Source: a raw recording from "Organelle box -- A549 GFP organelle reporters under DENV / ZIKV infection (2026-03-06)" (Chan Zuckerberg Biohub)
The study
Live A549 human lung adenocarcinoma cells, each well carrying one GFP-tagged organelle marker (MAP4, TOMM70, VPS35, ATG101, ATP1B3 or PEX3), are imaged on a spinning-disk confocal in two uninfected wells, a dengue-infected well and a Zika-infected well.

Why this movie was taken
It is one field of the dengue well C5, one of 9 dengue fields with this marker (9 Zika, 18 uninfected), collected so that organelle and cell appearance can be compared across conditions. Nobody chose it for what it shows. Left: GFP-ATP1B3, a plasma membrane marker, as a maximum projection that may not span the whole cell depth (gamma 0.7, fixed contrast, brightest parts can saturate). Right: label-free phase, one plane, of the same field. 0.353 µm per pixel. Only 4 frames, at 0, 6, 12 and 18 h after the first; filming began a few hours after virus was added, exact delay and dose not given. No channel reports which cells are infected. Cells can move, divide or detach unseen between frames. Bleaching, drift and focus are not corrected.

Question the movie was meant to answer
Do the distribution and brightness of the ATP1B3 signal, and the shape, number and arrangement of the cells, change over 18 h in the dengue-exposed well, and would any change differ from that in uninfected wells?

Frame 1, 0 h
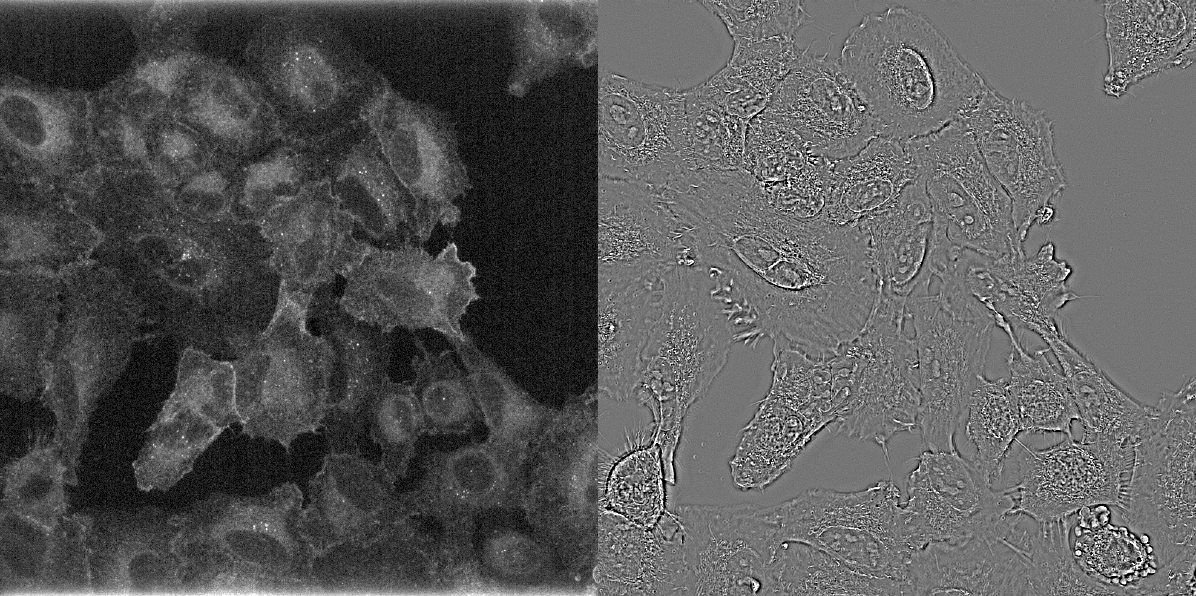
The dengue-exposed A549 cells are a well-spread, still subconfluent epithelial sheet, with roughly a fifth of the substrate bare and no field-wide damage at this time. ATP1B3 is a β subunit of the Na,K-ATPase. The β subunit folds with the catalytic α subunit in the ER, is glycosylated through the Golgi, and escorts the pump to the surface, where it exports sodium and imports potassium, sustaining cell volume and membrane potential. Here GFP-ATP1B3 marks thin cell borders and is strongest along ruffled free margins facing open substrate, where folded membrane probably stacks up signal. Haze over the cell bodies may combine upper and lower membrane with ER pools; nuclei are dimmer, and small puncta, often beside them, are probably endosomes or Golgi-derived carriers. Marker level differs between neighbours, so brightness alone cannot identify infection.

Dengue enters by endocytosis and replicates on remodelled ER, the same compartment where the pump is assembled, so infection could alter its delivery, or cells could round and detach. In phase, most cells are flat with clear nuclei and granular cytoplasm; one large, dim cell is binucleate. One cell is rounded and heavily blebbed. It may be dying, but blebs also form in mitosis (PMC4632591), and its marker shows no clear dark nucleus. Another is compact with retraction fibres, perhaps dividing or detaching. So soon after exposure, neither can be attributed to virus.

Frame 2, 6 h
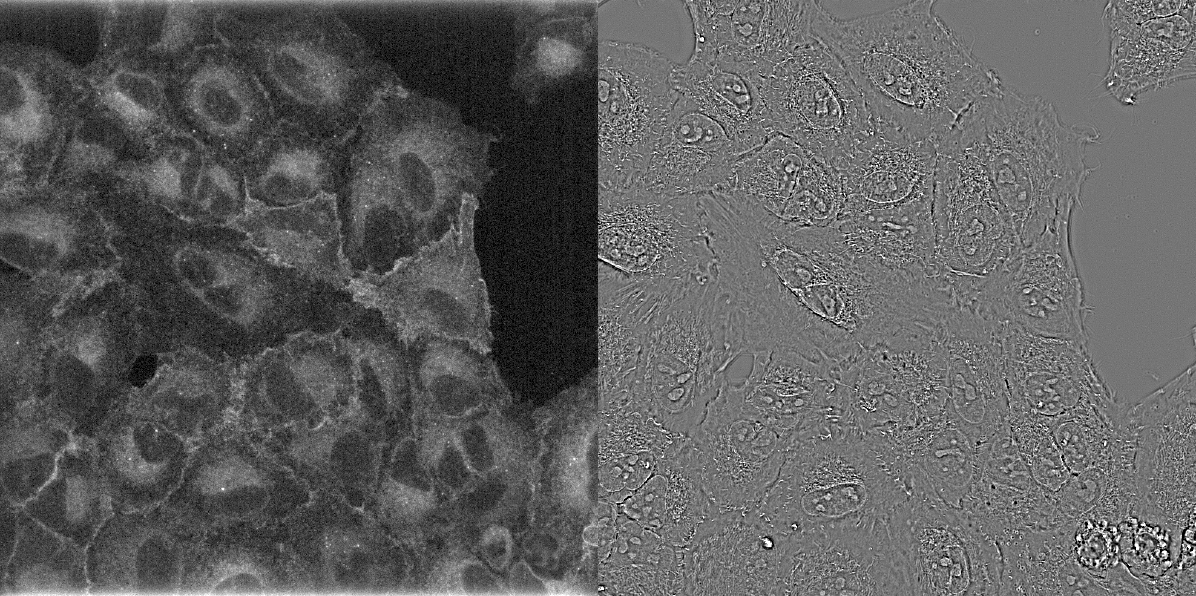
The sheet is closing over its open substrate: cells around the central gap have spread and moved together, leaving one hole of about 90 µm², while a second gap at the field edge has narrowed and a notch between two cells of the outer margin has closed. The rest of the outer free margin persists. Bare substrate has fallen from roughly a fifth of the field to about an eighth. Actin-driven lamellipodia probably did most of this work, and some division may have helped. Where the compact cell with retraction fibres sat, smaller cells now share sharp ATP1B3 borders, consistent with it having divided, though six hours is too long to be sure.

ATP1B3 still reaches the surface, marking new cell-cell contacts and the remaining edge. Mean marker signal over cells is up by nearly a third, with a hazy crescent beside many dark nuclei, and bright scattered puncta are fewer. This could mean more marker in the ER and Golgi, from ordinary synthesis or virus-altered trafficking, but a shifted focal range would look similar, and puncta also thin out in uninfected fields over these hours.

In place of the blebbed cell lie two abutting, granular cells, each with a dark nucleus surrounded by ATP1B3 signal. That fits division better than fragmentation, though a second stressed cell could have moved in. Another granular body sits at the field edge. Closure shows most cells are still motile and adherent, and uninfected fields close their gaps in the same way.

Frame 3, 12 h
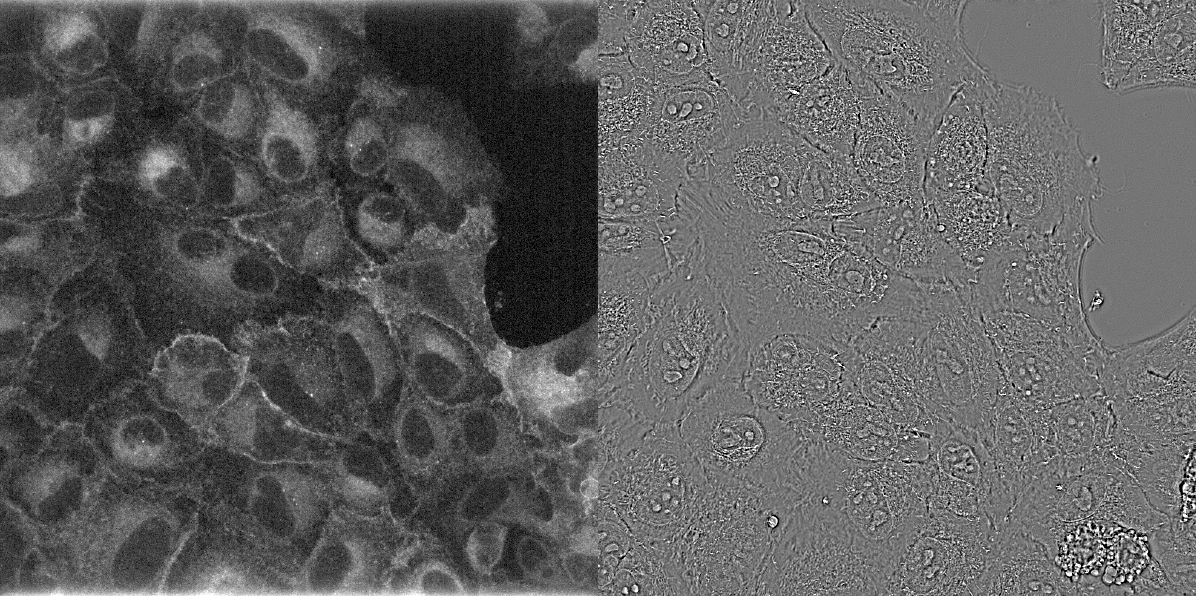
The epithelium keeps sealing itself: the small central hole and the gap at the field edge have both closed, and a brighter ATP1B3 cell at the outer margin now stands roughly 20 µm farther over open substrate than the margin there at 6 h. The two edge cells that already abutted at 6 h now share a broad, ATP1B3-rich contact, probably overlapping or folded membrane. Between this contact and the brighter cell, the nearly straight free edge has become a smooth concave arc, suggesting it is under actomyosin tension, although actin is not labelled. Lamellipodial crawling probably still contributes.

ATP1B3 continues to outline cell borders, so surface pools persist. Several cells now carry a compact bright patch on one side of the nucleus, sharper than the diffuse haze at 6 h. This fits marker held in ER or Golgi, but thicker, more crowded cells or a shifted focal range would also produce it. Dengue-remodelled ER is possible, not shown, and uninfected cells show such patches too.

Behind the margin, two compact, strongly granular cells occupy the place of what looked like one flat cell at 6 h, so they are probably recent daughters, though crowding or stress remains possible. The abutting pair of granular cells near the field corner persists with nuclei visible, so it is not simply debris, and death is not spreading widely.

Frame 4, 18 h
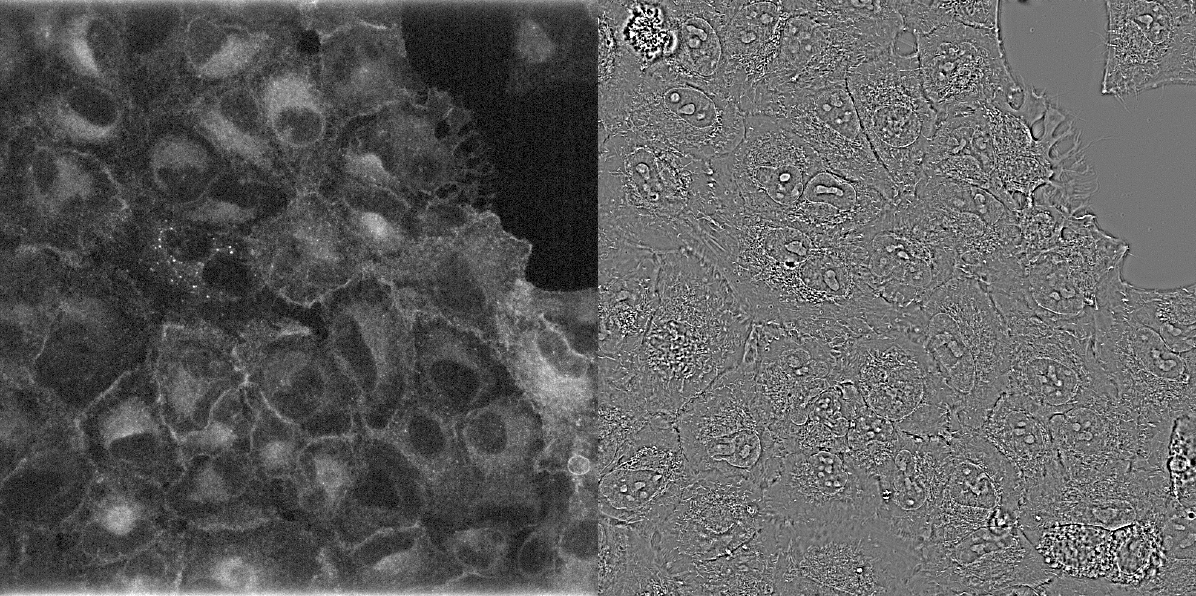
The epithelial margin is now advancing in one place and pulling back in another. The taut arc seen at 12 h has been partly filled by an edge cell, whose angular, ATP1B3-lined front reaches roughly 15 µm further onto open substrate, probably by lamellipodial crawling, and the brighter margin beside it has advanced nearly 20 µm more. A neighbour's smooth lamella has become a lacy fringe: its marker-lined tips remain near the old edge while the dense cell body now ends about 15 µm behind them. That fits retraction with membrane still tethered at adhesions.

The two compact, granular cells have lost their phase texture. Two flatter cells with clear nuclei and bright ATP1B3 patches now lie at nearly the same positions, so they probably flattened into the sheet, which argues for recent division or crowding over death. The granular pair in the corner has also widened, each with a visible nucleus.

ATP1B3 still marks borders, and perinuclear patches persist, while mean marker signal over cells is about a tenth below its 6 h value. The dim binucleate cell has gained bright puncta around its nuclei, probably endosomes or lysosomes holding internalised marker; its background haze has also fallen, so a focus change may help reveal them.

A new rounded, granular body with little ATP1B3 signal lies at the opposite edge of the field, probably a dead or dying cell that may have drifted in. Apart from one new hole under 10 µm wide, the sheet remains intact, and nothing here identifies a dengue effect.

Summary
A549 cells form a motile, proliferative epithelium. ATP1B3, a Na,K-ATPase β subunit, folds with the α subunit in the ER and escorts the pump to the surface, where it maintains ion gradients and cell volume; unassembled subunits cannot leave the ER (PMC8192048). At 0 h the dengue-exposed sheet was subconfluent, with a large central gap and ATP1B3-rich ruffled margins. By 6 h cells had converged, leaving one small hole; this and a second gap at the field edge were closed at 12 h. Bare substrate fell from about 21% to 12, 10 and 7% of the field. Crawling probably did most of this. Division is likely at several sites where one cell was followed by two, including the blebbed cell of 0 h, though none was caught. ATP1B3 outlined the new contacts, so surface marker persisted, while haze beside nuclei strengthened at 6 h and compact patches stood out at 12 and 18 h. At 12 h part of the outer margin formed a smooth arc. By 18 h an edge cell had advanced about 15 µm into it while a neighbour retracted, leaving a lacy fringe. Apparently dead bodies stayed few, and the sheet remained essentially intact.

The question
Partly. Arrangement clearly changed: gaps filled, cells packed more closely and the margin was remodelled, without widespread rounding or loss. Three uninfected fields from two wells also fill their gaps, so this needs no virus. ATP1B3 distribution probably changed: borders persisted and perinuclear patches sharpened, but uninfected cells show such patches too, and a count of bright cell-body patches did not separate the conditions. Brightness differs in trend: mean signal over cells here rose nearly 30% by 6 h, then fell about 10% by 18 h. Two other fields of the dengue well also peaked at 6 h and fell about 15-17%, whereas the three uninfected fields ended 9-16% above their 6 h values. That difference is suggestive, not established: fields of one dengue well are not independent replicates, infected cells are unmarked, and crowding, focus and bleaching are uncorrected.

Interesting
1. After 6 h, mean ATP1B3 signal fell in all three dengue fields examined but ended higher in all three uninfected ones. Reduced synthesis or surface delivery during infection is possible, but well-to-well focus or density could do the same. I am moderately sure of the measured difference, unsure of its cause. Test with replicate wells, full z-stacks, surface labelling and viral E or NS3 staining.

2. Compact perinuclear patches could be Golgi or ER marker. Dengue and Zika concentrate ER beside the nucleus in their replication compartments (PMC10754076), and stress can retain the pump's β subunit in the ER of A549 cells, as high CO2 does (PMC7073107), yet similar patches occur without virus here. Test with Golgi and ER markers alongside viral staining.

3. The large, dim cell, binucleate from 0 h, shows puncta at 0 h, few bright ones at 6 and 12 h, then many at 18 h. Its haze is weakest when puncta are clearest, so focus may explain part of the fluctuation. Confidence is low. Test with minute-scale imaging, LAMP1 or Rab markers and surface-label uptake.

4. At 18 h one edge cell has ATP1B3-lined strands reaching its former edge while its body lies about 15 µm behind, beside an advancing neighbour. Retraction with tethered membrane is likely. Test with frequent imaging, actin and paxillin labels, and myosin inhibition.

